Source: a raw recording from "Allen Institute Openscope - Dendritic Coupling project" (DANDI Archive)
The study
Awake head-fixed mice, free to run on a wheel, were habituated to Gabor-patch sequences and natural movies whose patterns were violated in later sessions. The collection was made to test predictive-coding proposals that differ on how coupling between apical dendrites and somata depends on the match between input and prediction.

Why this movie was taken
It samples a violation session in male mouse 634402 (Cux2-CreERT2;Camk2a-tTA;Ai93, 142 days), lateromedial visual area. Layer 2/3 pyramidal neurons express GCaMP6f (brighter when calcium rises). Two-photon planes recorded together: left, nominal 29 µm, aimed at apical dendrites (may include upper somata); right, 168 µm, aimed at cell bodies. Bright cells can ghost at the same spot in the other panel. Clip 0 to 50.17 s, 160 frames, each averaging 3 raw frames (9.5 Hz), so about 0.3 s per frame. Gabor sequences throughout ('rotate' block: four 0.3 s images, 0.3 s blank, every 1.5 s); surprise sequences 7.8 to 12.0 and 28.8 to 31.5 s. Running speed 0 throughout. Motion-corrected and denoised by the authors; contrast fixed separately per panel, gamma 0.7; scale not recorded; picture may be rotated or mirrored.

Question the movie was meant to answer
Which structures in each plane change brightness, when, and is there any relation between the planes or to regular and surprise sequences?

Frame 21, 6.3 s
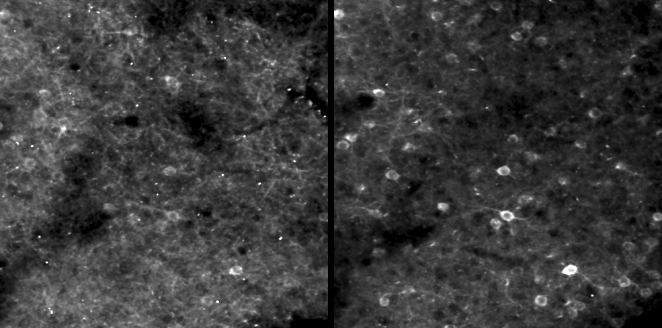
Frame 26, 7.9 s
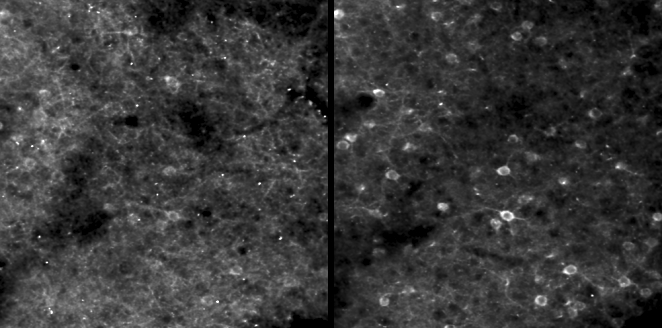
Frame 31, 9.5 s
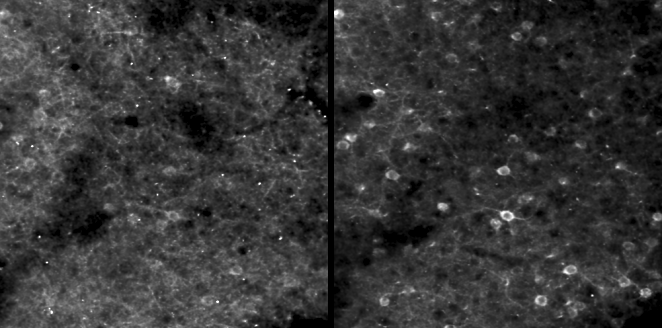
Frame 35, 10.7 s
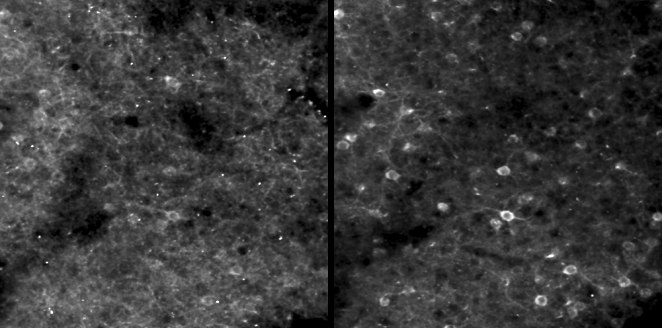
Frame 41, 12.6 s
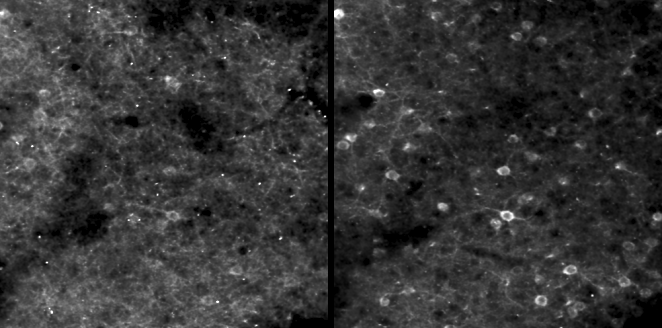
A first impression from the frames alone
The most active neuron fires almost only just after a sequence begins. The notes compared this cell with the surprise blocks but not with the 1.5 s sequence cycle. Both surprise blocks start on the same cycle (7.8 and 28.8 s are 14 cycles apart), so if the clock is unbroken, sequences start at 1.8, 7.8, 10.8, 22.8, 33.3, 34.8, 37.8, 42.3 and 43.8 s, among others. The noted first-rise or flare times (2.2, 7.9, 11.0, 23.0, 33.4, 35.0, 37.9, 42.6, 44.2 s) all fall about 0.1 to 0.4 s after a start; only the 1.3 s event does not. That is nine of ten events in a window covering well under half the cycle. The likely reading is a neuron tuned to the first Gabor image, or to image onset after the blank, that responds on a minority of trials. If so, its firing at 7.9 s came at the start of a surprise sequence. If the violation comes in a later image, that firing could not be a response to it. The phase was noticed after the fact, mixes onset and peak times, and has about 0.3 s resolution.

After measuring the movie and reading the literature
A neuron keeps time with the picture sequence
In 50 seconds one visual-cortex neuron fired in about a third of repeats of a 1.5-second picture sequence, with 10 of 12 calcium rises just after the first picture, while what is probably the same cell had fired around the fourth picture the day before.

What cannot be tested comes first. Without stimulus tables, neither the cell's receptive field nor its orientation preference can be examined, and the raw-rate, whole-session alignment the first reader proposed is out of reach. The cause of the timing is therefore inferred.

The timing itself is seen. In this 50 s clip the flagged soma shows twelve calcium rises, and ten start 0.06-0.37 s into the 1.5 s Gabor cycle. They occupy 10 of 33 sequences. Locking at the known period has p=0.0007 with bursts kept intact, and both halves of the clip agree. Two measurements are weaker: shuffling gaps between events gives p=0.07, and a blind search over all periods, though it peaks at 1.495-1.50 s, gives p=0.11. One large event, at 1.26 s, is off phase.

The data are denoised, averaged in threes and one short excerpt. Averaging cannot make the locking, since the null used the same frame grid, and an unlocked cell in the same movie stays unlocked. It does blur latency to about 0.3 s, so the image is less certain than the phase. The excerpt does limit generality, and denoising may smear onsets. Whole-field brightness shows no comparable modulation.

The previous day's clip changes the interpretation. The surrounding field registers well, and a soma lies exactly where this cell should be. Its events are locked more strongly (11 of 12 at 0.86-1.23 s; p=2.5e-5), near the fourth image. If it is the same cell, a fixed taste for onsets after a blank is unlikely. Ordinary local tuning is simpler: in the earlier dataset with this paradigm, Gabor locations were redrawn each day and mean orientation varied between sequences. Whether that holds here is unknown. The shift rests on one cell; of three matched ROIs active on both days, only this one was clearly locked on both. Blocks also differed in type.

The first reader's point about surprise holds by design: surprise sequences begin at the first image and the published violation is the fourth, so the 7.9 s firing preceded it. Surprise sequences show no excess (2 of 5 vs 8 of 28), with little power.

Clear locking is uncommon: 6 of 63 usable ROIs in six movies pass false-discovery control, all in this mouse's two violation sessions.

The nearest paper opened, PMC10860604, already warns that single-cell responses can follow receptive-field overlap with Gabor locations. What is left is a one-cell example in LM, useful mainly as a caution when a cell happens to fire inside a surprise block.

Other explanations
1. Generic onset after the blank (about 15%). For: day-142 phase; other structures in the main movie favour 0.01-0.23 s. Against: the registered cell fires near image D on day 141. Survives if the somata differ or block type matters.

2. Different cells on the two days (about 10%). For: larger transients and higher baseline on day 141 (1738 vs 1542). Against: exact registered offset. Each would still be sequence-locked.

3. Chance, noticed after the fact (about 5%). For: gap permutation p=0.07, any-period scan p=0.11. Against: p=0.0007 at the known period, both halves agree, separate locking on day 141; a strong cell in the same movie (268,239) shows R=0.13, so the method does not create locking.

4. Image B response on day 142 (about 4%). Signal continues in the B slot, but the fit puts the rise at or before B onset. Raw-rate data needed.

5. Surprise response at 7.9 s (about 1%). Interval lengths of 4.2 and 2.7 s equal whole cycles plus 1.2 s, so surprise sequences start at A; in the published design the violation is the fourth image. Responses in 2 of 5 surprise vs 8 of 28 other sequences (p=0.63) show no excess but have little power.

6. Light leak, motion, crosstalk or frame averaging (<1%): see full report.

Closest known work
Nearest: PMC10860604 (opened), Gillon et al. 2024. Same: A-B-C-D-G Gabor sequences of 0.3 s images, L2/3 somata and apical dendrites, cells tracked over days, violation in the fourth image; it warns that a cell's D/U preference can follow overlap between its receptive field and Gabor locations. Differs: earlier dataset, its orientation-tuning argument is phrased for VisP, metric is D-G vs U-G selectivity. In the passages read it does not report a tracked cell moving its preferred slot.

PMC10192216 (opened), Gillon et al. 2023 data descriptor. Same paradigm; states that locations and sizes were resampled between mice and days. No such single-cell result in the passages read.

PMC7132908 (not opened; abstract opening only): sparse, unreliable single-unit responses in mouse V1. Differs in stimulus, area and method.

Left as new: only a one-cell LM example of a locked response whose slot differs between consecutive days.

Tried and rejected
- Surprise enrichment: 2 of 5 surprise vs 8 of 28 other sequences in the main movie, p=0.63; in 074, 1 of 6 vs 10 of 27, p=0.64 (correcting a count of 9). Too few to test.
- Shared onset volley: (325,21) at the panel edge and (158,275) favour phase 0.15-0.23, but correlate only 0.02 and 0.20 with the cell.
- My earlier wording that the period scan by itself picks out the clock: withdrawn, any-period p=0.11.
- My earlier wording that no ROI in other mice passes p<0.01: corrected, one in 637 has p=0.003 on the frame-grid test.
- Day shift as a rule for cells: not supported, 1 cell.
- Day 105 (002): the spot at (186,224) has 5 events, 2 in the blank; poor shape match; not testable.
- Apical coupling: the superficial signal is mostly ghost; no dendritic claim.

